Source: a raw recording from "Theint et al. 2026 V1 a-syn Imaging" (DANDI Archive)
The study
Lewy body dementias involve alpha-synuclein aggregates in cortical neurons and impaired visual perception. Thy1-jRGECO1a mice were injected in V1 with alpha-synuclein pre-formed fibrils, which seed aggregates, or with a control solution, then imaged awake through a cranial window over the following months. The authors ask how this pathology affects spontaneous and visually evoked neuronal activity.

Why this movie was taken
It is one of many recordings in the collection, not chosen for what it shows and possibly uneventful. Mouse 969, awake and head-fixed, faces a black screen with no visual stimulus, 4 months after injection; the file does not say which injection. Upper layers of V1. The red calcium indicator jRGECO1a brightens when neurons and their processes fire; aggregates are not reported. Left: fluorescence, fixed contrast. Right: same field, dF/F against each pixel's 30th percentile, 0% black to +71% white, smoothed; faint flickering grain is photon noise. 150 frames, 0.4 s apart, 0 to 59.6 s, excerpted from a longer recording; each averages 4 raw frames (10 Hz), so fast events are blurred. Pixels 1.1 µm; each panel about 410 µm wide. Sideways motion was aligned; motion in depth and bleaching were not corrected. The view may be rotated or mirrored.

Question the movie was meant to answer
Without visual stimulation, which cells or processes change in brightness, when, how strongly, and separately or together?

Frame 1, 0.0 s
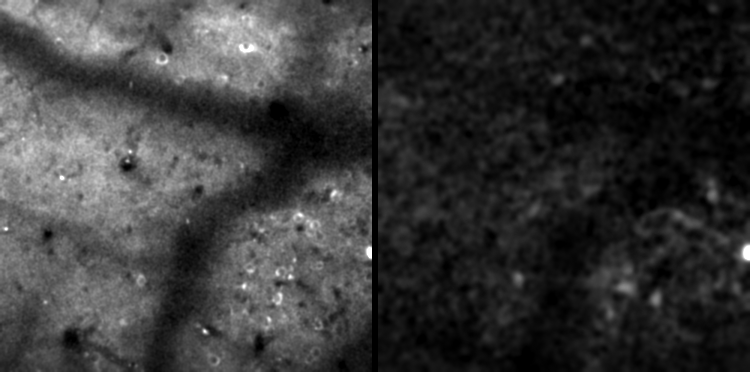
This is a patch of upper-layer visual cortex in an awake mouse, where excitatory neurons sit in a dense felt of dendrites and axons (neuropil) fed by blood vessels. The Thy1 promoter drives jRGECO1a mainly in pyramidal neurons. The sparse cell bodies look like rings because the indicator fills the cytoplasm and is largely kept out of the nucleus. The broad dark branching bands are shadows of vessels; the lumen holds no indicator, but the faint light in a band probably comes from labelled tissue around and beneath it. Spikes open voltage-gated calcium channels, so calcium rises quickly and then clears. In anaesthetised Thy1-jRGECO1a mice the signal halves in 0.11 to 0.18 s after visual responses (PMC6181368), and in 0.39 s with viral expression (PMC4846379), so a signal can legitimately vanish within one or two of these 0.4 s steps. With the screen black, any activity must come from ongoing cortical drive, behavioural state or other inputs, and the question is whether cells fire alone or together. The injection is unknown, so nothing here can be assigned to synuclein pathology.

At the start, the neuropil is weakly raised, by about 5 to 9%. One cell or thick process at the field's edge is strongly active, saturating at or above 71% dF/F. A thin, curved process running toward it is weakly raised, and is probably one of its dendrites, although movement at a vessel margin could look similar. A few small spots among the clustered cell bodies below the vessel fork are modestly raised too, so the strong activity is local, on top of a weak shared rise.

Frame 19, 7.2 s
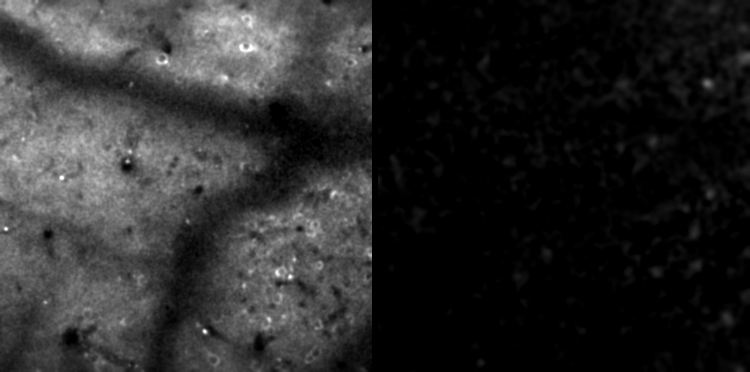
Somata in the patch beyond the vessel fork fire in separate pulses, while the neuropil twice brightens over a wide area. The edge source stays at the ceiling to 0.8 s, then loses roughly 40 to 50% of its signal per step until it is near baseline at 2.4 s. It is back at 70% within one step at 4.8 s and fades the same way after 5.2 s. A steep rise and gradual fall, repeated in one place, is what bursts of spikes followed by calcium clearance produce. A compact soma near the vessel saturates at 1.2 to 1.6 s, is strong at 4.0 s and high again from 5.6 to 6.4 s, while a neighbour peaks at 2.4 s, so these cells take turns. By 7.2 s the patch is almost at baseline.

At 1.6 s the patch neuropil gains about 19% and the tissue across the lower vessel 14%, but the tissue beyond the upper vessel only 2%; the rise fades over 0.8 s or more. At 4.0 s all of it gains about 10% and most is gone one step later. The light in the lower and upper vessel shadows rises 17% and 5% at 1.6 s, like the tissue beside each. The shadows therefore cannot serve as an indicator-free control, and the uneven spread does not fit a change in illumination. Shared calcium entry in axons and dendrites is plausible, with some tissue movement not excluded.

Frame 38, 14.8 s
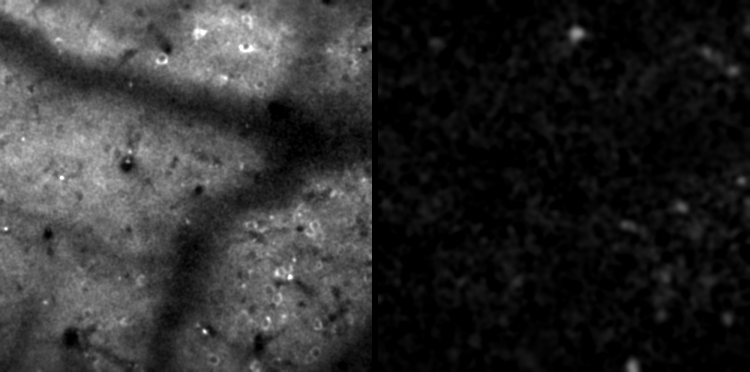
Individual somata keep brightening in brief, partly overlapping episodes, with no strong field-wide surge. The largest burst is in a soma below the fork: it jumps to the ceiling at 10.0 and 10.4 s, is at 51% by 10.8 s and 26% by 11.2 s, and has returned to its quiet ring by 12.0 s, the course expected of spikes followed by calcium clearance. The near-vessel soma is active at other moments, raised at 8.4 s and stronger at 12.4 s. An adjoining cell glows briefly at 12.4 s, and another patch cell is weakly raised from 10.8 to 11.6 s and again at 14.0 s. Such overlap could reflect shared input or chance.

Beyond the upper vessel, a cell near the field's edge stays raised from 11.2 to 12.0 s. Another cell on that side lights up at 14.4 s and is brightest at 14.8 s, with a source at the lower edge, while the prominent rings nearby look much as before, so firing is the better explanation. At 8.4 s the neuropil across the lower vessel rises about 9%, with weak threads in it, but the rest of the tissue does not follow. By 13.6 s the patch is quiet.

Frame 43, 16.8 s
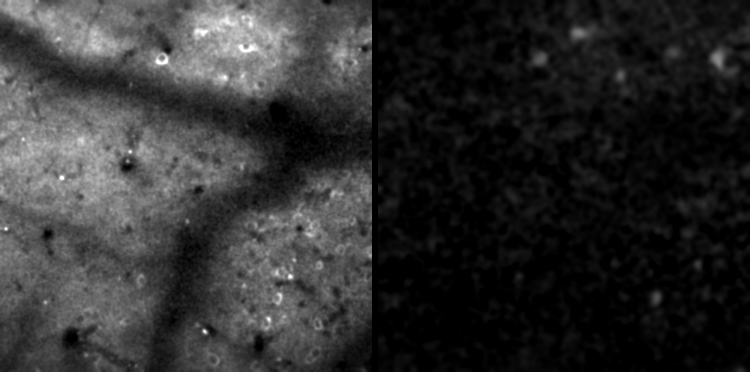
Activity moves from cell to cell over about two seconds, each source rising and fading in place. By 15.2 s a tapered source beside the upper vessel brightens, probably a soma with an attached dendrite, and it stays weakly raised, with dips, to 16.8 s. A soma just below the fork is modestly raised from 14.4 s, peaks at 54% at 16.0 s and falls to 24% one step later. A neighbour is briefly raised at 15.6 s, so the two overlap without peaking together.

The cell across the vessel that was bright at 14.8 s is almost dark at 15.2 s and raised again at 16.8 s. A drop that fast is within reach of jRGECO1a, and the cell keeps the same position and shape each time, so repeated firing remains the simpler reading. By 16.8 s several other sources on that side are raised with it while the patch below the fork is quiet apart from one cell. Fixed bright spots and small vessel profiles hardly change, so a depth shift is not needed to explain this switch.

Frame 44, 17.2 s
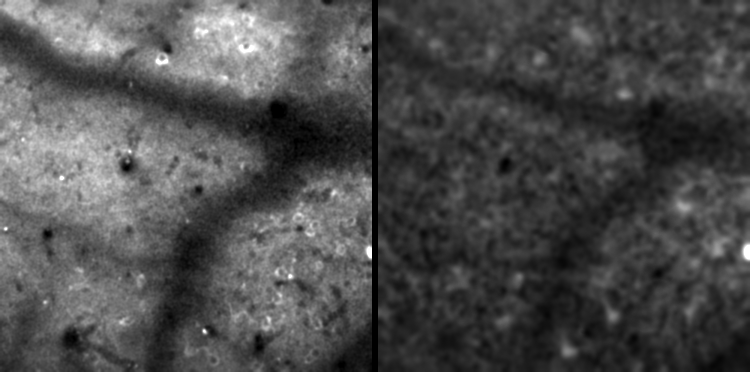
The whole neuropil brightens together, the strongest shared rise so far. Within one 0.4 s step fluorescence gains 14 to 18% on both sides of the vessel. The light in the vessel shadows gains a similar 17 to 20%, as expected if it comes from surrounding labelled tissue. Many axons and dendrites taking in calcium together would look like this, and in other awake-mouse recordings such surges often accompany movement or arousal. A change in illumination fits less well, because bright spots that have been constant so far gain nothing over the tissue around them, whereas brighter light would raise them by the same 14 to 18%.

The edge source switches on in the same step, from 2% to the ceiling. Other local sources stand out too: a soma beside the fork and a few tapered, process-like shapes deeper in the patch. The cell near the field's edge across the vessel, bright at 16.8 s, has sunk into the raised background.

The round vessel profile near the fork looks darker because its lumen gains almost nothing while the tissue around it brightens. Some patch rings change and a small tissue movement is possible, but it is a poor explanation for so uniform a gain.

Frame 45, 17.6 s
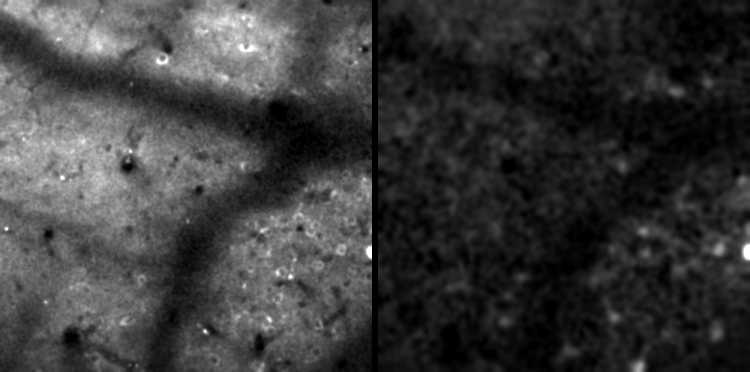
The neuropil surge falls to about half within one 0.4 s step, leaving 6 to 10% across the tissue. That is a speed calcium clearance can produce with jRGECO1a, whose signal halves within a few tenths of a second, so the fall does not argue against shared activity in axons and dendrites. The image also shifts sideways by about half a micrometre and the round vessel profile at the fork loses contrast as its surroundings dim. The mouse may therefore have moved, and a movement or arousal signal could itself drive such a surge; no behavioural record is shown here to test that.

The soma beside the fork fades from 44 to 20%, about as fast as the neuropil. The edge source stays saturated and its small neighbour stays at about 40%, so both outlast the shared rise and are good candidates for continued local activity. Other compact sources appear beside the vessel, in the patch and at the lower edge, and probably belong to cells whose signals are easier to see as the background falls, or that have just fired.

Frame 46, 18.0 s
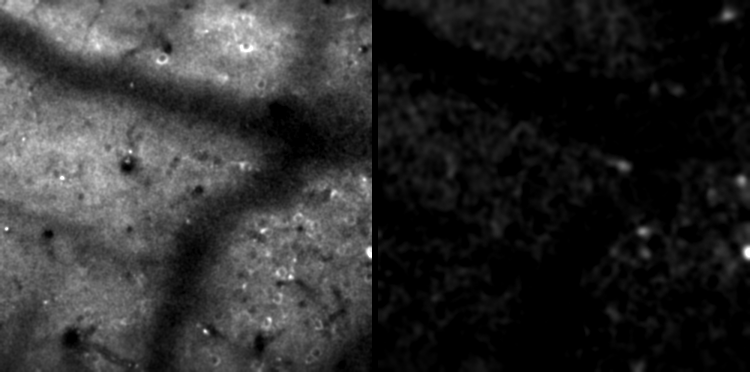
The neuropil completes its decay, from 14 to 18% at the peak through 6 to 10% to 0 to 3% now. Roughly halving at each step, it follows the course of a shared calcium signal being cleared. The shadows of the upper and lower vessels go further, to 4 to 6% below their own baseline. That extra darkening is not shared by the tissue; a slight displacement or a change in vessel width could cause it.

Against this quieter background, a few sources stay raised. The edge source remains saturated, and two neighbouring cells near the fork persist as their surroundings dim, which favours local calcium over the field-wide change. Compact sources near the field's edge strengthen. At the vessel margin a faint spot becomes a brighter body with a short tail, perhaps a soma and dendrite firing. The edge source's small neighbour has dropped from about 40 to 13%, quick but within the indicator's range.

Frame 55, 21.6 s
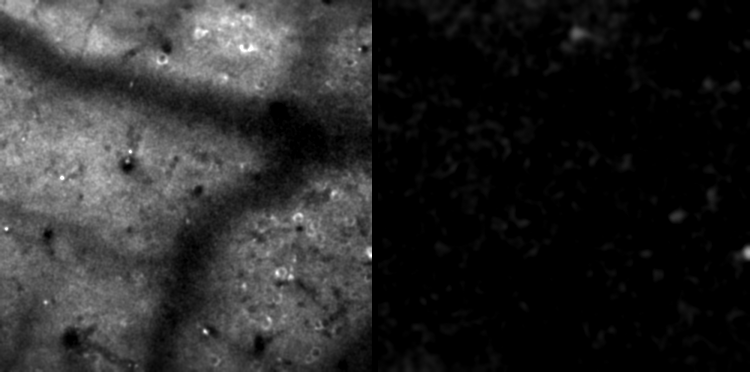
Activity in the cell patch passes between neighbouring somata and then subsides, so by 21.6 s most of the tissue is at baseline. A small group beside the fork peaks at 18.8 s, two of its cells reaching about 40%, as one of the pair raised at 18.0 s goes dark within a step. One member stays at about 36% to 19.6 s and then fades by 20.4 s, a course of about two seconds that fits repeated spikes and calcium clearance. The vessel-margin source peaks at 18.8 s and fades gradually by 20.0 s, which also supports a calcium decay.

From 20.0 to 20.8 s a weak, banded rise of a few per cent adds thin threads. Fixed bright spots change most at this point, so here brief movement is the better explanation. Across the vessel, a soma is weakly raised on and off up to 21.6 s in one position while its neighbour stays unchanged, probably firing at a low rate. The edge source stays high from 17.2 to 19.6 s, drops at 20.0 s and recovers only partly; its cropped position makes small shifts matter, but several seconds of sustained signal suggest prolonged firing.

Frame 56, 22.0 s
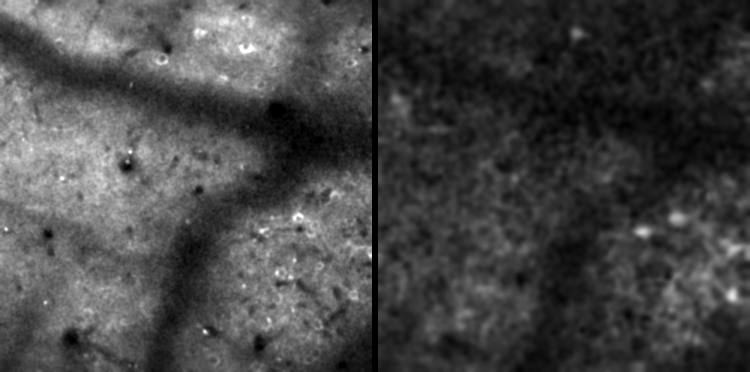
Another abrupt rise in the neuropil begins, this time strongest below and beside the fork. Within 0.4 s the cell patch gains about 20% and the tissue across the lower vessel 19%, against 10% in the fork and 7% beyond the upper vessel. The vessel shadows gain 8 to 13%. Shared synaptic drive reaching one part of the field more than another would raise calcium in this graded way, whereas a change in illumination would be even. Several fixed bright spots lose contrast and patch rings change, so movement blurs this frame too; blur alone should not add light, though a small depth shift could contribute.

Three somata flare on top of the rise. The one near the fork, faint at 21.6 s, stays in place and reaches 48%; a neighbour beside the vessel reaches 53% and a compact source deeper in the patch 60%, both from near zero. The edge source is little changed at about 38%, while an adjoining branched shape brightens beside it, perhaps its dendrites.

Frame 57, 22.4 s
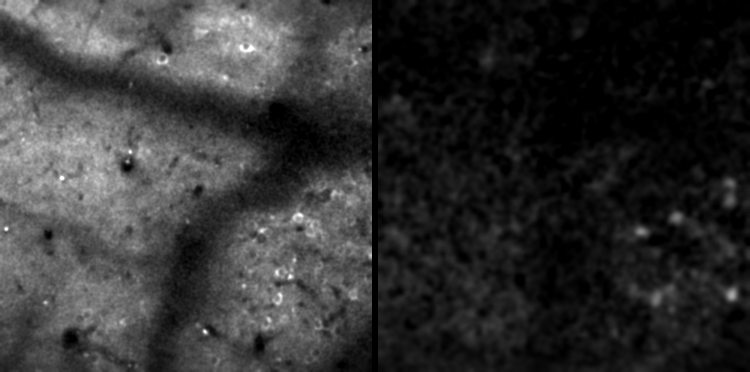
The neuropil rise is now decaying: tissue that had gained about 20% keeps about 8%, in the patch and across the lower vessel, and the less affected tissue is back at 0 to 2%. Losing a little over half in 0.4 s is what jRGECO1a would show as calcium clears, so the speed of the fall does not separate shared activity from movement. The regional gradient, kept as it fades, favours at least a partly real signal.

Three compact sources outlast it without moving: the soma near the fork falls from 48 to 31%, its neighbour beside the vessel from 53 to 33% and the deeper source from 60 to 42%. Their steady, similar loss fits calcium clearance in three cells that fired together with the neuropil.

The edge source fades to about 14%, and the adjoining branched shape with it. A pair of sources near the field's edge emerges, and a deep patch ring brightens to 30%, perhaps beginning to fire.

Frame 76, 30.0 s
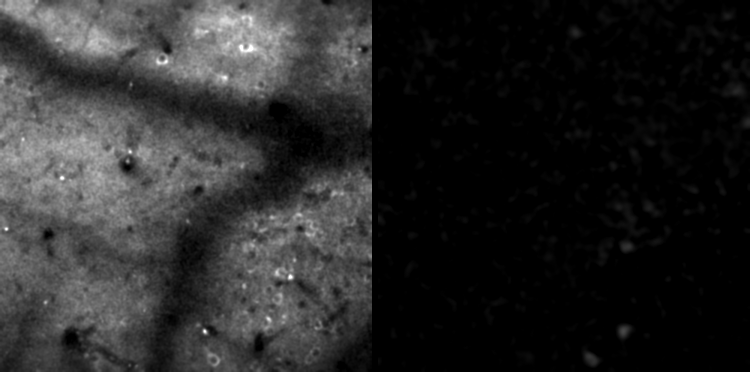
A soma deep in the patch gives the clearest burst so far. It is at 30% at 22.4 s, sits at the ceiling from 22.8 to 23.6 s, is still high at 24.0 s and falls to 27% by 24.4 s. Its ring is in place before and after, and the whole cell body glows in between, so a burst of spikes with calcium clearing over about a second fits well. A source near the edge, about 100 µm away, saturates in the same step and fades in parallel, while another edge source joins at 23.6 s. One shared episode could be common input or chance.

From 24.8 to 25.6 s a small group by the vessel is raised, including the near-vessel soma. Then a patch soma and a tapered cell near the field's lower edge, about 140 µm apart, brighten together twice, at 27.6 s and again from 28.8 to 29.6 s. The tapered cell's ring brightens and dims in place while a fixed bright spot beside it stays constant, so this is firing, not a change of focus. The repeat makes shared drive more likely than a single coincidence would.

The neuropil stays within a few per cent of baseline, and at 30.0 s the tissue is nearly quiet.

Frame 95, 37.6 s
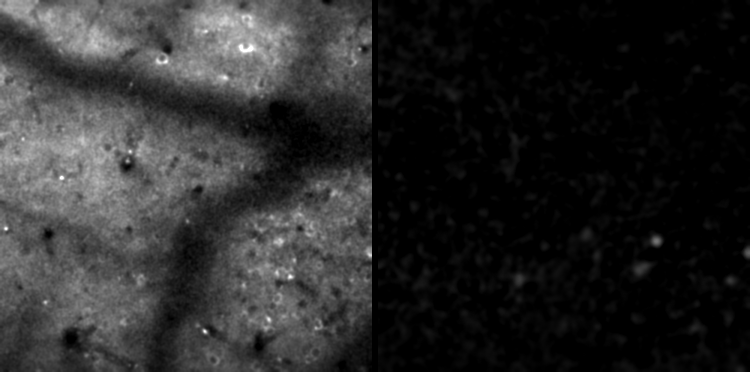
Somata keep brightening briefly and mostly one after another, with no tissue-wide rise. At 31.2 s a cell toward the field's edge reaches 60% together with two weaker neighbours; one step later it is dark and the neighbour nearer the vessel jumps to the ceiling, then falls to 32% at 32.0 s. Bursts handed between adjacent cells within a step fit spikes and fast calcium clearance, and could reflect local connections, though one episode cannot show that. The source at the vessel margin is raised again at 32.0 to 32.4 s.

A soma across the lower vessel brightens at 33.6 s and fades over the next second, its ring growing and dimming in place. A cytoplasmic ring should do exactly this when calcium rises and falls, so no drift in depth is needed.

The edge source has two bouts, at 34.0 to 35.6 s and at 36.8 to 37.2 s, each with an abrupt start. A patch soma is raised with it at 35.2 s and much more strongly at 37.2 s, and both fall by more than half at 37.6 s. They overlap, but the edge source starts first each time.

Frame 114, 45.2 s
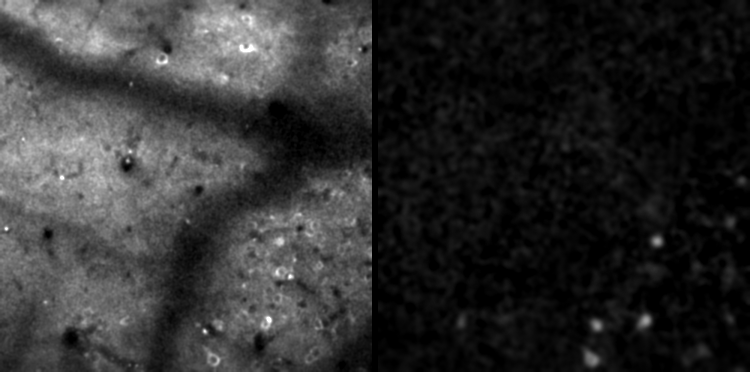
Two somata fire together at 40.0 s, as they did earlier. The lower-edge cell climbs from 39.2 s, the patch soma starts a step later, both reach the ceiling at 40.0 s and both fall by about a third by 40.4 s and to about 20% by 40.8 s. The lower-edge cell's ring and tapered dendrite brighten in place while the fixed bright spot beside it does not change, so refocusing can be set aside. This is their third joint episode after 27.6 and 28.8 s, and both are again modestly raised from 44.4 to 45.2 s, so common input, direct or through the local network, is now more likely than chance. A cell across the lower vessel also peaks at 40.0 to 40.4 s.

The edge source follows its own schedule: active from 38.0 to 39.2 s, quiet at 40.0 to 40.4 s, saturated at 41.2 to 41.6 s, and silent by 43.2 s. Each bout starts abruptly and fades over about a second, which fits independent bursts.

A deep patch cell fires at 41.6 s and more strongly at 44.4 to 44.8 s, when it saturates; at 45.2 s it is already decaying. At 42.8 s a ring cell beyond the upper vessel brightens in place while the neuropil stays quiet, probably another isolated burst.

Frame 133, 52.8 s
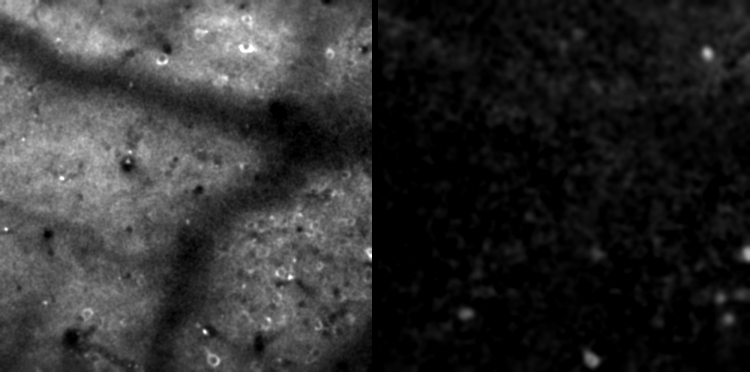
The cortex goes nearly quiet at 47.6 s, then activity returns in scattered cells. At 48.8 s the deep patch soma saturates and its whole body glows; it fades to 18% by 49.6 s, which fits a burst of spikes and calcium clearance. The edge source starts at 48.0 s, stays near the ceiling from 48.8 to 50.0 s and then decays over more than a second. The curved process seen at the start joins it at 48.8 s, which strengthens the idea that they are one cell. At 49.6 s short branches and neuropil around the edge source brighten as well. The patch neuropil gains 5 to 8% from 48.8 to 49.6 s and is near baseline by 50.0 s, outlasting a single step as a modest shared calcium rise would.

At 50.8 s the patch soma that fired at 40.0 s is bright again, and the lower-edge cell is weakly raised with it. The lower-edge cell then peaks at 52.4 s, again with the patch soma, and is fading at 52.8 s; its ring is visible throughout. By 52.8 s a cell beyond the upper vessel has lit up while two prominent rings nearby are unchanged, favouring firing. A cell across the lower vessel is weakly raised around 50.4 and 52.8 s, its ring brightening in step.

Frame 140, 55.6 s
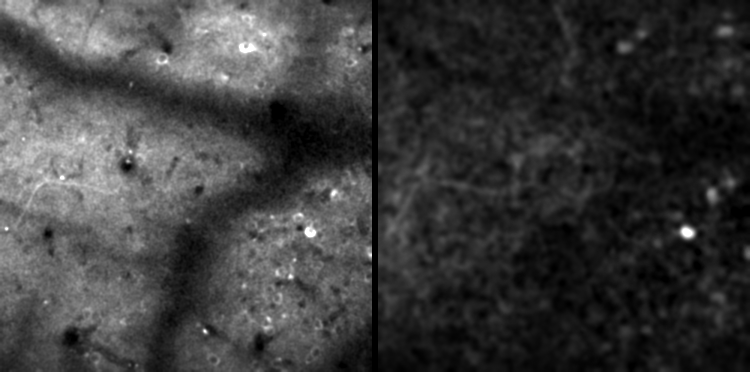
A long, branching process in the quiet tissue across the lower vessel lights up within one 0.4 s step. At 55.6 s it stands out for well over 100 µm, in the raw image as well, on a neuropil rise of 7 to 12% that the vessel shadows share. Bright spots beside it, nearby round vessel profiles and the prominent rings beyond the upper vessel barely change. Calcium entering an axon or thin dendrite is therefore the likelier cause than a depth shift, although its decay is not yet seen.

In the same step a soma below the fork saturates. Its ring was already in place and weakly raised from 54.4 s, and now the whole body glows, so a burst of spikes is likely. Two neighbours by the vessel rise too, but shared input is unproven.

The edge source stays bright to 54.8 s, then fades over about 0.8 s, consistent with calcium clearance. The cell across the lower vessel and the lower-edge cell are quiet, their rings dim as expected of cytoplasm with little calcium; the bright spot beside the lower-edge cell is unchanged.

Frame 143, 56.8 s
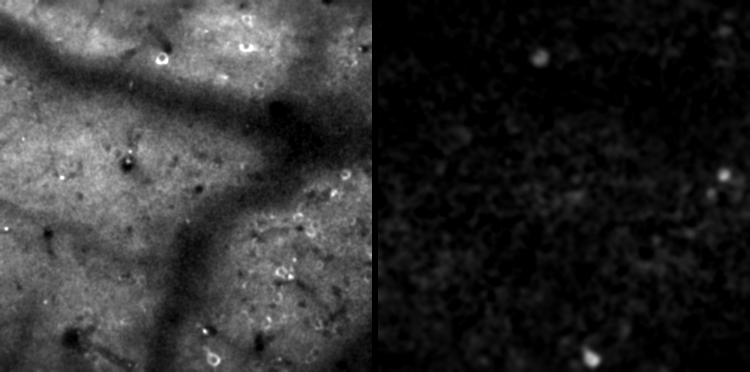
The long process across the lower vessel keeps brightening to 56.0 s, with a side branch clearer, while its far part weakens. By 56.4 s little or none of it is left, and the neuropil around it falls more slowly, from 11 to 7, 6 and then 3%. Losing most of a signal within 0.4 s is within the range of jRGECO1a in Thy1 mice (PMC6181368), and the bright spots and vessel profiles beside the process stay the same. A calcium event travelling through one axon or thin dendrite is thus the better reading, although refocusing of so thin a structure cannot be fully excluded.

The soma below the fork falls to about half by 56.0 s, is faint at 56.4 s and gone by 56.8 s while its ring remains, supporting a spike burst followed by clearance. A neighbour by the vessel peaks later, at 56.0 s, so they are not tightly synchronous.

As the neuropil quiets, one prominent ring beyond the upper vessel brightens in place at 56.4 and 56.8 s, probably firing. The lower-edge cell's ring brightens at 56.4 s and more at 56.8 s, again beside an unchanging bright spot, so it too is probably firing.

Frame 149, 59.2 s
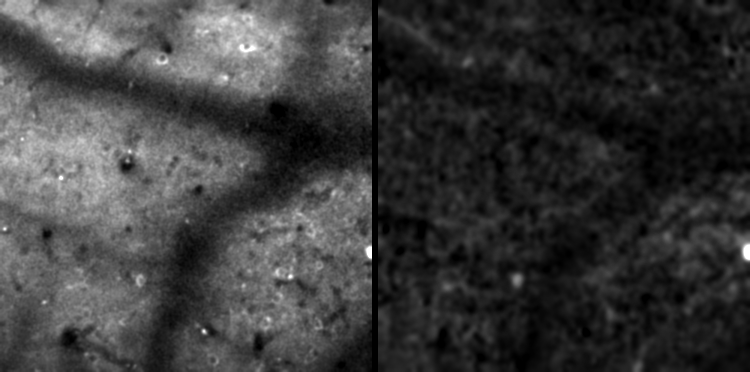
A weak tissue-wide rise begins as the edge source switches from about 10% to saturated within one 0.4 s step. At 59.2 s the neuropil gains 6 to 9% everywhere and the vessel shadows a similar 7 to 9%. This is smaller than the rises at 17.2, 22.0 and 55.6 s. Shared input could drive it, as could movement: the image shifts sideways by about half a micrometre, fixed bright spots lose some contrast, several patch rings fade and a bright strip outlines the upper vessel's margin. As at 17.2 s, the edge source turns on in the same step, which a burst arriving with a wider network event would explain.

Before this, the cortex was quiet apart from scattered sources. The prominent ring cell beyond the upper vessel is faint at 57.2 s and gone by 57.6 s while its ring remains, supporting a brief burst. A small group near the fork brightens at 58.0 to 58.4 s and is nearly gone by 58.8 s, probably brief co-firing of neighbours. The lower-edge cell fades after 57.6 s and the cell across the lower vessel brightens from 58.8 s, each ring changing in place with its signal.

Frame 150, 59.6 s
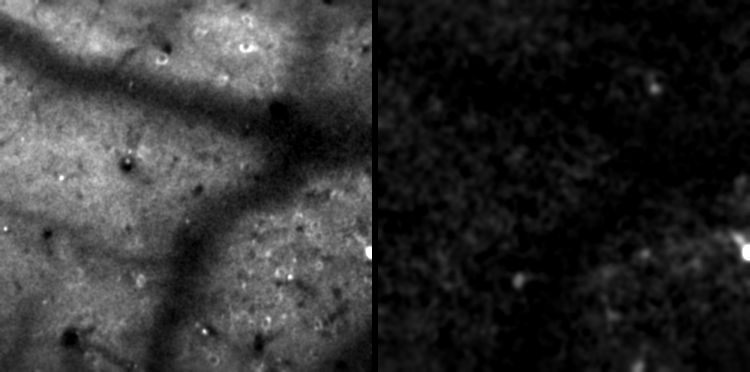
The tissue-wide rise falls back within one step, from 6 to 9% to 2 to 5% in the neuropil, with the most left in the cell patch, and the vessel shadows return to baseline. The bright strip along the upper vessel's margin disappears. Calcium clearance could produce this fall, but the rise was small and came with visible displacement, so movement may account for much of it.

The edge source stays saturated while the tissue dims, and a short process joined to it brightens. Calcium spreading through a soma and its dendrite would look like this, although refocusing could also reveal the process. A compact source beside the upper vessel strengthens against the falling background, perhaps local firing, but its decay is unseen. The cell across the lower vessel keeps its ring and a similar signal.

Over the minute, the best-supported activity is scattered somatic bursts, on which a few brief rises shared by the neuropil are superimposed.

